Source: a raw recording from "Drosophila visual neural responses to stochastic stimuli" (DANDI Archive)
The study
The authors image neurons of the motion-detection circuit in the optic lobe of living flies viewing visual stimuli. They alter ion channel expression in single cell types to ask how input timing sets the speed tuning of motion detection. Mi1 neurons excite T4, the direction-selective cells for light edges.

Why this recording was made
It is one of a set comparing Mi1 in control flies and in flies with the bacterial sodium channel NaChBac in Mi1. This female has NaChBac. Mi1 carries the voltage indicator ArcLight, which dims slightly on depolarisation. One two-photon fluorescence panel (930 nm excitation); no label names the bright bands. Clip 0 to 59.69 s, 195 frames, each averaging 4 raw frames (1331-2110 of 8498). Times assume the stated 13 Hz; the series header says 3 Hz, taken to be an error. Scale and the stimulus during the clip are not stored. Frames appear already motion-corrected (possible black margins and jumps), smoothed by 1 px and enlarged 2x, with fixed contrast, gamma 0.8 and no bleaching correction. Averaging hides fast changes, and voltage signals may be too small to see. Horizontal stripes or uniform flicker are probably stray stimulus light. The clip was not chosen for its content.

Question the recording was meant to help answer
How does Mi1 voltage follow visual stimuli over time, and does NaChBac expression alter this?

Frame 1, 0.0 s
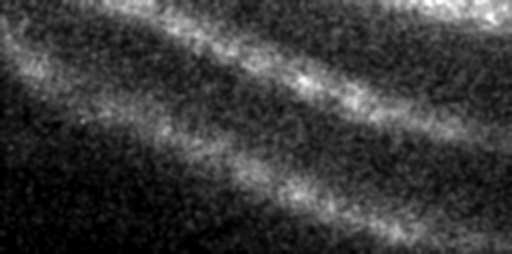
Mi1 neurons repeat once per column across the fly's medulla, each carrying information about one point in visual space. From other work, light hyperpolarises photoreceptor target L1, which reduces its glutamatergic inhibition of Mi1, so Mi1 depolarises to brightening, mostly in graded fashion; GABAergic inhibition also helps set this ON preference (PMC6845231). Mi1 axons then release acetylcholine onto T4 dendrites in layer M10, where the relative timing of neighbouring inputs helps create direction selectivity.

Here many Mi1 cells' arbors merge into three roughly parallel ArcLight bands, because the same cell type branches at the same depths in every column. They are probably M1 (the brightest, cut off at the edge), M5 (the middle) and M9/10 (the most proximal, dimmer), with the signal-poor region beyond that last band lying proximal to Mi1's terminals. The absence of cell bodies there fits this order, since Mi1 somata sit distally. Brighter clumps along the bands may be individual columns' arbors, and thin neurites crossing between layers are barely resolved.

NaChBac, a slowly inactivating sodium channel, could amplify or reshape Mi1's depolarisations, altering the timing T4 receives. The arbors remain well layered despite its expression. Their voltage cannot be read from one frame, because brightness also depends on membrane density and ArcLight level; only later dimming or brightening can report it.

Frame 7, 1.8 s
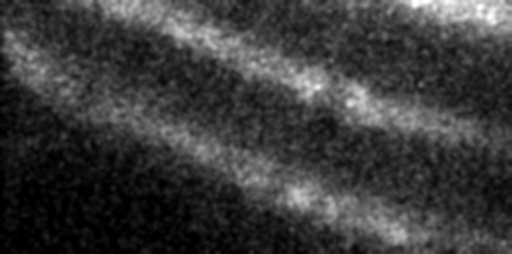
The Mi1 arbors show no resolvable voltage change over these 1.8 s: neither the probable M5 band nor the probable M9/10 band dims or brightens beyond its frame-to-frame flicker. That does not mean the cells are silent. ArcLight typically changes by only a few percent during graded responses, and averaging about 0.3 s per frame would blunt brief depolarisations. Neighbouring columns seeing light and dark at different times could also cancel within a band. There is likewise no sign of a large, sustained shift in potential shared by all the cells, though NaChBac could still be altering smaller or faster responses.

The two bright M5 clumps keep their places, with a dimmer gap between them, and so does the main clump in the proximal band. This persistence favours fixed arbor structure, probably column-sized, over passing activity.

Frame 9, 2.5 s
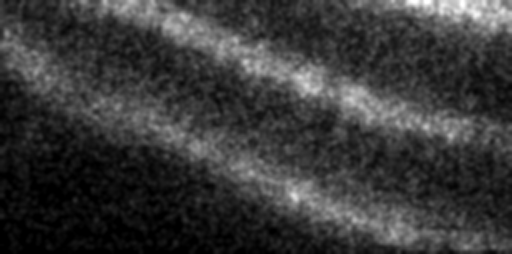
The Mi1 arbors again show no voltage change that can be separated from noise. The main clump in the probable M9/10 layer looks diffuse at 2.2 s and has a compact bright core by 2.5 s, while the M5 clumps become slightly smoother. These local changes are no larger than neighbouring-frame flicker, so they do not show individual Mi1 terminals hyperpolarising or depolarising.

The M5 and M9/10 clumps also shift slightly together. Shared displacement points to small movement of the brain, probably not fully removed by motion correction, rather than remodelling of the arbors, which would be unlikely to move two layers in step within a second. This matters for reading voltage: slight movement, especially in depth, can bring different membrane into focus and mimic ArcLight dimming or brightening. A convincing response would need to persist or repeat in the same column, ideally in time with the stimulus.

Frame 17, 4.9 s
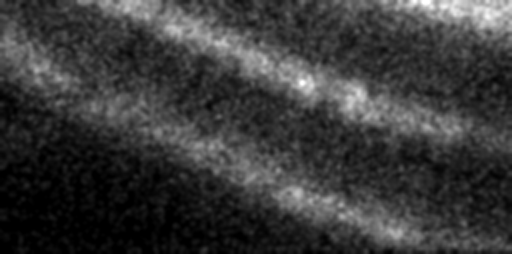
The Mi1 terminals give no convincing voltage response over these 2.4 s, although the M9/10 layer runs about 2% dim from 2.8 s onward. Taken alone this could be a shared depolarisation of the terminals. M5 does not dim with it, however, and the sparsely labelled M6-8 stretch and the tissue proximal to the terminals lose light over the same broad horizontal strip of the image. Where little Mi1 membrane lies, the loss in absolute signal is about as large as in M9/10, so a change in stray background light is the simpler reading.

The two M5 clumps both have sharp cores at 3.4 s. By 3.7 s only the one nearer the cut-off M1 band's bright end has softened. The main M9/10 clump is more diffuse at 4.9 s while an M5 core is sharp. One Mi1 cell spans all these layers, so a slow change in its potential would probably spread along the neurite and alter its M5 and M9/10 arbors together. The test is limited because we cannot trace which clumps belong to the same column.

In other neurons, NaChBac commonly produces plateau depolarisations longer than 100 ms (PMC12487611). A large, shared plateau of that kind should dim M5 as well as M9/10 for consecutive frames, which does not happen here; smaller graded changes remain possible.

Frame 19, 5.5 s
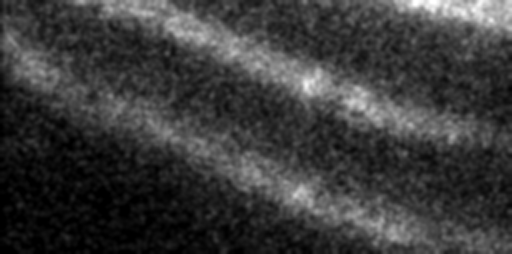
The Mi1 cells again give no voltage response that stands out from noise. M9/10 remains slightly dim, as it was over the preceding seconds, and M5 stays near its usual level, so there is no new sign of a depolarisation shared along the axons. The main M9/10 clump is no clearly more compact at 5.5 s than at 4.9 s, and the cores of the two M5 clumps vary from frame to frame. Differences this small between layers carry little weight as evidence for or against a voltage change.

The M5 and M9/10 clumps also shift slightly in the same direction along the layers, again favouring small residual brain movement over arbor change.

The space between these bands stays dim. It probably corresponds to M6-M8, where, from other work, Mi1 sends mainly a thin axon with few branches. Little ArcLight-bearing membrane lies there, so graded signals passing toward T4 would be hardest to detect in that stretch.

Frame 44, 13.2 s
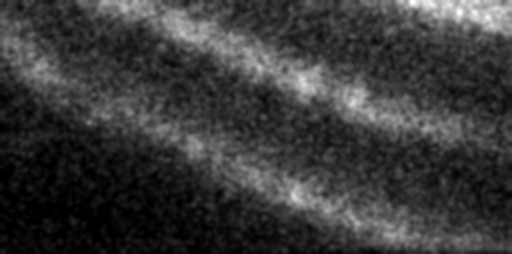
The Mi1 population keeps a broadly steady ArcLight level over these 7.7 s, with no lasting dimming or brightening of the M5 or M9/10 arbors. This extends the evidence against a large, slow voltage swing shared across columns. It does not give the cells' resting potential. If NaChBac held Mi1 tonically depolarised from before the clip began, the arbors could look just as steady, and only comparison with control flies or a calibrated response could reveal it.

The dim gap between the two M5 clumps is clearest at 8.0-9.2 s, partly fills by 10.8-12.0 s and is visible again at 13.2 s. Local hyperpolarisation of the membrane there could brighten it, but noise or a slight focus shift explains this equally well. The main M9/10 clump also softens and sharpens without a lasting trend. Both patterns return to familiar positions, again favouring stable column-scale anatomy.

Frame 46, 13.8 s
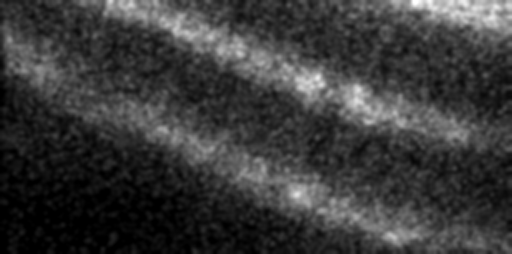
The Mi1 cells show no clear voltage response over these 0.6 s. The two M5 clumps look slightly brighter and better separated by 13.8 s, and the main M9/10 clump, softer at 13.5 s, has a compact core again. Brightening in both layers could mean hyperpolarisation, but it is small, lasts at most two frames, and comes with a slight joint shift of the layers. Residual brain movement or a focus change is at least as likely. The return of the dim gap between the M5 clumps again supports fixed, probably column-scale anatomy.

In other work, Mi1 responds to brief light flashes with a depolarisation lasting roughly a hundred milliseconds, sometimes followed by an opposite swing. Both phases could fall within one averaged frame here and partly cancel. The steady arbors therefore say little about the response timing that matters to T4, or about whether NaChBac has changed it.

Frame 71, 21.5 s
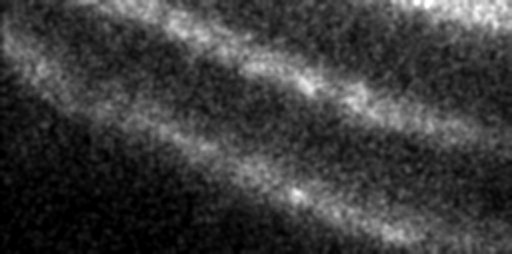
The Mi1 cells show no lasting voltage change over these 7.7 s, as neither the M5 nor the M9/10 arbors drift brighter or dimmer. The main M9/10 clump switches between compact and diffuse from one frame to the next: compact at 16.3 s, diffuse at 17.8 s, compact again at 18.2 s and sharply cored at 21.5 s. A NaChBac plateau in those terminals would be expected to dim them for more than one frame. The M5 arbors do not dim with the clump, so noise or a small focus shift is the simpler reading. The clump's return to the same place again points to fixed anatomy.

ArcLight's fluorescent protein is also pH-sensitive, and in other neurons heavy activity can acidify the cytoplasm. The steady arbors give no sign of a large, progressive acidification, which would dim the probe much as depolarisation does. Strong bleaching is not apparent either, although slow opposing effects could cancel. None of this reveals how NaChBac affects stimulus-locked responses.

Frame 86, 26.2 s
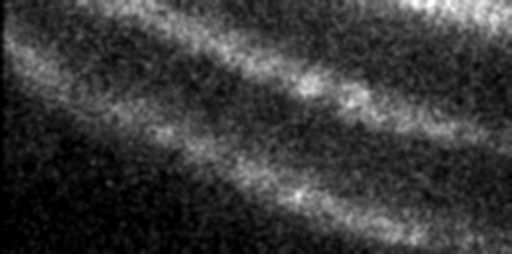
The Mi1 cells still show no voltage response that can be separated from noise over these 4.7 s. Of the two M5 clumps, the one farther from the cut-off M1 band's bright end is sharper at 22.2 s, the two are about equally bright at 23.1 s, and the farther one is again the brighter at 24.0 s. Adjacent columns polarising at different times could produce such an exchange, as each Mi1 follows its own point in visual space, but it is within flicker and passes in under a second.

From other work, Mi1's dendrites in both M1 and M5 receive glutamate signals of the kind expected from L1 (PMC6845231), so M5 is an input site where light-driven changes would be expected. The M9/10 clump, near the output to T4, is compact at 24.0 s, diffuse at 24.6 s and compact again by 26.2 s, without a sustained M5 change alongside. At 26.2 s M1 and M5 dim by about 7% and 5% for that frame while M9/10 does not, and a dark margin left by motion correction appears at the same moment. Movement therefore explains the drop better than depolarisation of the input arbors alone. Any NaChBac effect remains unresolved.

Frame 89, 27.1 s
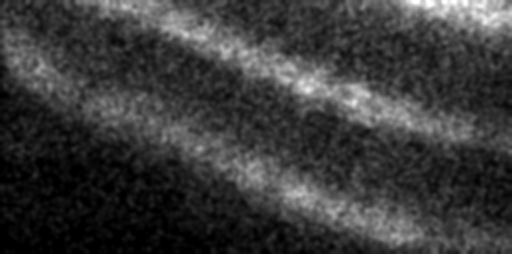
The Mi1 cells show no voltage response that can be separated from noise over this 0.9 s. Both M5 clumps keep their places while their small bright cores rearrange from frame to frame, and the gap between them looks slightly fuller at 27.1 s. The main M9/10 clump is compact at 26.2-26.5 s and broader by 26.8-27.1 s, without an accompanying dimming of M5. A local depolarisation of the terminals could soften that clump, but the change is close to flicker, so noise or a slight focus shift is simpler.

Steady arbors also leave the state of NaChBac open. In other work, this channel opens on depolarisation, then inactivates over hundreds of milliseconds and recovers slowly. In Mi1 it could therefore be closed and available, or partly inactivated by a lasting depolarisation, and ArcLight brightness could look equally steady in either case.

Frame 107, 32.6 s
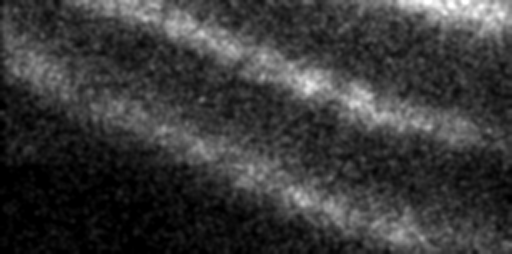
The Mi1 cells show no lasting voltage change over these 5.5 s, but the interval ends with a slight dimming. In its last three frames M9/10 runs about 3% below its usual level and M5 about 1.5%, the direction expected of a depolarisation shared by many columns. Tissue proximal to the terminals, with little Mi1 membrane, is dim too, so a small focus or background change is at least as likely.

The two M5 clumps stay in place and the gap between them, fuller at 27.1 s, is clear again from 28.0 s, so that filling was passing. The main M9/10 clump is softer at 28.9-29.8 s and more compact at 30.8-31.7 s, without a matching M5 change, again within flicker. A faint patch with a flat lower edge, just proximal to the terminals, has been there in every frame. It is therefore weakly fluorescent tissue, not light from the stimulus, and says nothing about what the fly was seeing.

In calcium recordings, Mi1 answers a light step with a transient that settles to a lower plateau (PMC13211874). Fairly quiet averages are therefore compatible with ordinary signalling as well as with altered NaChBac-driven responses.

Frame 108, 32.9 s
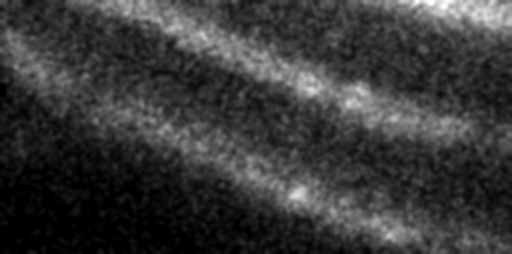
The Mi1 terminals as a layer stay about 4% dimmer than usual across this 0.3 s step, with M5 falling to about 3% below its usual level, while the main M9/10 clump gathers into a compact, much brighter core by 32.9 s. The two signs conflict if read as voltage: dimming means depolarisation, brightening means hyperpolarisation. Neighbouring columns can differ, but the core has sharpened repeatedly in the same place, and neither the M5 clumps nor the rest of M9/10 brighten with it. The layers also shift slightly, so noise with a small movement or focus change is a sufficient explanation.

If the core's brightening were voltage, it would mean hyperpolarisation of those terminals, and so probably less acetylcholine release onto T4. NaChBac opening would drive the opposite change, a dimming, so this core is not evidence of the channel at work. The layer-wide dimming has the right direction for it, but it is small and, so far, brief.

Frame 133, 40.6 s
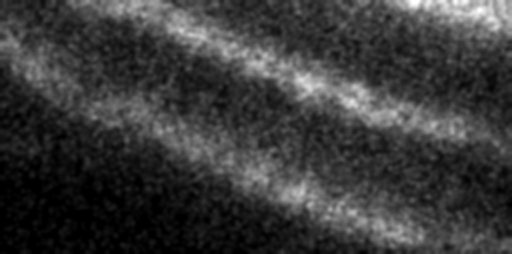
The Mi1 arbors recover from a brief shared dimming early in these 7.7 s. From about 31.4 to 33.8 s M1, M5 and M9/10 all averaged roughly 2% below their usual levels, and M9/10 is back by 34.2 s. M5 dips again by nearly 3% at 38.8-39.7 s, with a smaller dip in M9/10. A depolarisation shared by many columns, for example to a large bright stimulus, would look like this. So would a small change of focus, and the fact that tissue poor in Mi1 membrane also darkened during the first dip favours that reading.

The compact core of the main M9/10 clump at 32.9 s is softer by 34.2 s, returns in part at 35.4 and 38.2 s, and is diffuse again at 40.6 s. The two M5 clumps persist, and the gap between them partly fills at 36.9 s. Nothing in the M5 clumps follows the M9/10 clump consistently.

In several other neuron types NaChBac produces plateau-like depolarisations longer than 100 ms (PMC12487611). In Mi1, such an event should dim one column's M5 and M9/10 arbors together. None is apparent, but single clumps flicker so much that a one-second dimming under about 10% would be missed. Mi1 may also be too strongly shunted by its synaptic and potassium conductances to fire this way, leaving NaChBac to alter only graded responses.

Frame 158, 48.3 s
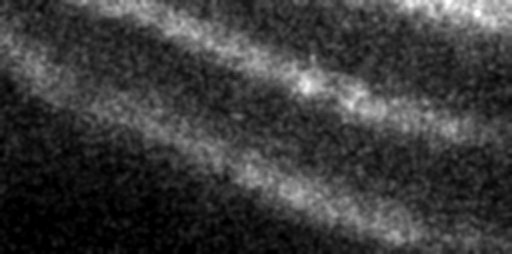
The Mi1 arbors brighten together for about 1.2 s near the end of this interval, the clearest change of its kind so far. From 46.8 to 48.0 s M5 averages about 3% above its usual level, peaking near 6% at 47.4 s, and M9/10 averages nearly 2%, peaking near 4%. By 48.3 s both are near baseline. With ArcLight, brightening means hyperpolarisation, so many columns could have been inhibited at once, as L1 would do if a large part of the scene darkened. NaChBac opening would do the opposite.

That reading is not secure. The M1 arbors, which are also an input site of the same cells, do not brighten on average, though only an edge of that layer is in view. The sparsely labelled M6-8 stretch and the proximal tissue brighten as well, so a slight focus or illumination change could explain it.

The main M9/10 clump alternates between compact and diffuse frames throughout and is diffuse at 48.3 s, when the M5 clump farther from the bright end of M1 is sharp. At 48.3 s that M5 clump also has a faint spur pointing distally. It could be a stretch of Mi1 axon running toward M1, but it is absent from the preceding frames.

Chronically altered excitability can change native channels: in Kenyon cells, NaChBac lowered excitability, apparently with a compensating loss of native sodium current (PMC12487611). Mi1 may partly compensate too, which this movie cannot test without control flies.

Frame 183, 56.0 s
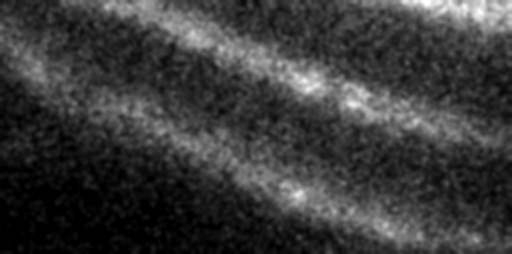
The Mi1 cells show no lasting voltage change over these 7.7 s. The shared brightening seen shortly before has not persisted, with M5 and M9/10 fluctuating around their usual levels. The two M5 clumps soften at 49.5 s, then stay distinct through 56.0 s with the dim gap between them. The main M9/10 clump has a small bright core at 50.8 s, is broader at 52.3-53.5 s and is compact again at 56.0 s. M5 does not follow these changes, which remain within flicker. The distal spur on the M5 clump at 48.3 s does not reappear; an axon stretch should have persisted unless focus shifted, so that spur was probably a passing speck.

If the fly is seeing stochastic light, as the dataset title suggests, each Mi1 would be driven up and down many times a second, and those swings would largely average out within each 0.3 s frame. Its response could then be recovered only by correlating each column's ArcLight signal with the stimulus it saw. Any change NaChBac makes would appear in the timing and shape of that average, compared with control flies, rather than in arbor brightness here.

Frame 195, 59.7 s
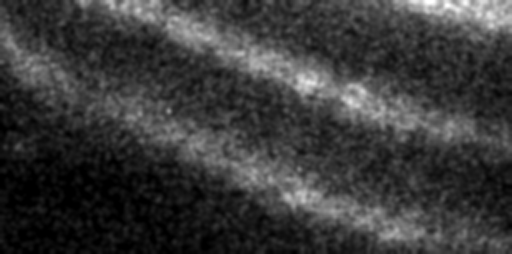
The Mi1 cells end the clip as they began, with no lasting voltage change in M5 or M9/10. The main M9/10 clump is compact at 56.6-57.2 s, softer at 57.8-58.5 s, briefly sharp at 59.1 s and diffuse again at 59.7 s. The two M5 clumps stay put and do not follow it, so these changes remain within flicker.

Over the whole minute, the same clumps return to the same places, which supports stable, probably column-scale arbors despite NaChBac. Averaged over 2.5 s, M5 and M9/10 never leave their usual level by more than about 2%, so there is no sign of large, sustained depolarisations shared across columns. The small shared changes, a dimming at 31.4-33.8 s and a brightening at 46.8-48.0 s, could be voltage or focus. The movie leaves open faster or smaller signals, and whether the cells' resting potential is altered.

ArcLight itself responds over tens of milliseconds (PMC3842285), so it would smooth Mi1's fast voltage changes even without frame averaging. Because control flies carry the same indicator, a difference in their stimulus-locked responses could still reveal whether NaChBac changes the timing of Mi1's input to T4.

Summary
Mi1 neurons repeat once per medulla column and relay brightness changes at one point in visual space. From other work, light relieves L1's glutamatergic inhibition, with GABAergic inhibition contributing (PMC6845231); Mi1 depolarises, and its axon releases acetylcholine onto T4 in M10. Here the arbors of many Mi1 cells form three ArcLight bands, probably M1, M5 and M9/10. The whole-minute average also reveals thin axons crossing the sparsely labelled stretches between them.

From 0 to 59.7 s neither M5 nor M9/10 dimmed or brightened lastingly. Two M5 clumps and one main M9/10 clump kept their places (0.0, 26.2, 59.7 s), so they are probably fixed, perhaps column-sized arbors. The M9/10 clump was compact at 21.5 and 32.9 s and diffuse at 2.2 and 59.7 s, but these states did not carry over from frame to frame and M5 did not follow, as expected of noise. Two small changes were shared between layers: M1, M5 and M9/10 dimmed by about 2% at 31.4-33.8 s, and M5 and M9/10 brightened by about 3% and 2% at 46.8-48.0 s. A 2% dimming of M9/10 at 2.8-5.5 s crossed tissue with little Mi1 membrane and fits stray background light. Joint layer shifts (by 2.5 and 5.5 s) and a dark margin (26.2 s) fit residual brain movement.

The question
This movie does not show how Mi1 voltage follows visual stimuli, or whether NaChBac alters it. The dimming at 31.4-33.8 s has the direction of a shared depolarisation and the brightening at 46.8-48.0 s that of a hyperpolarisation, but tissue with little Mi1 membrane changed too, and the stimulus is not stored, so focus or illumination changes remain at least as likely. Two control flies recorded in the same way show whole-field swings at least as large, so neither change marks NaChBac. Frames of about 0.3 s would blunt graded responses lasting roughly a hundred milliseconds. The limited result is negative: a dimming of 4% or more lasting over a second in both M5 and M9/10 would almost certainly have stood out, and none did. Resting potential, and single-column events below about 10%, remain open. An answer needs unaveraged signals per column, aligned to the stimulus and compared with control flies.

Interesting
1. Mi1 arbors remain sharply layered despite NaChBac (all frames), much as in a control fly of the same set. Layering may tolerate altered excitability, or the channel may have been expressed too late to disturb it. Layering is clear, but its cause is uncertain. Test: compare single-cell labelled arbors in control flies and flies expressing NaChBac early or late.

2. M5 and M9/10 brightened together for about a second at 46.8-48.0 s, peaking near 6% and 4%, while M1 did not change on average. Many columns might have hyperpolarised at once to a darkening scene, or focus might have shifted. Confidence is low, because M6-8 and proximal tissue also brightened and M1 is barely in view. Test: align the unaveraged recording with the stimulus, with a voltage-insensitive marker to correct for movement.

3. M5 is about 1.35 times as bright as M9/10 after background subtraction. It may hold more Mi1 membrane, or ArcLight may reach the terminals less well; optical depth could contribute. The difference is clear here but its cause is not, and in one control fly the likely proximal band held the brightest spots. Test: compare ArcLight with a general membrane marker in fixed brains.

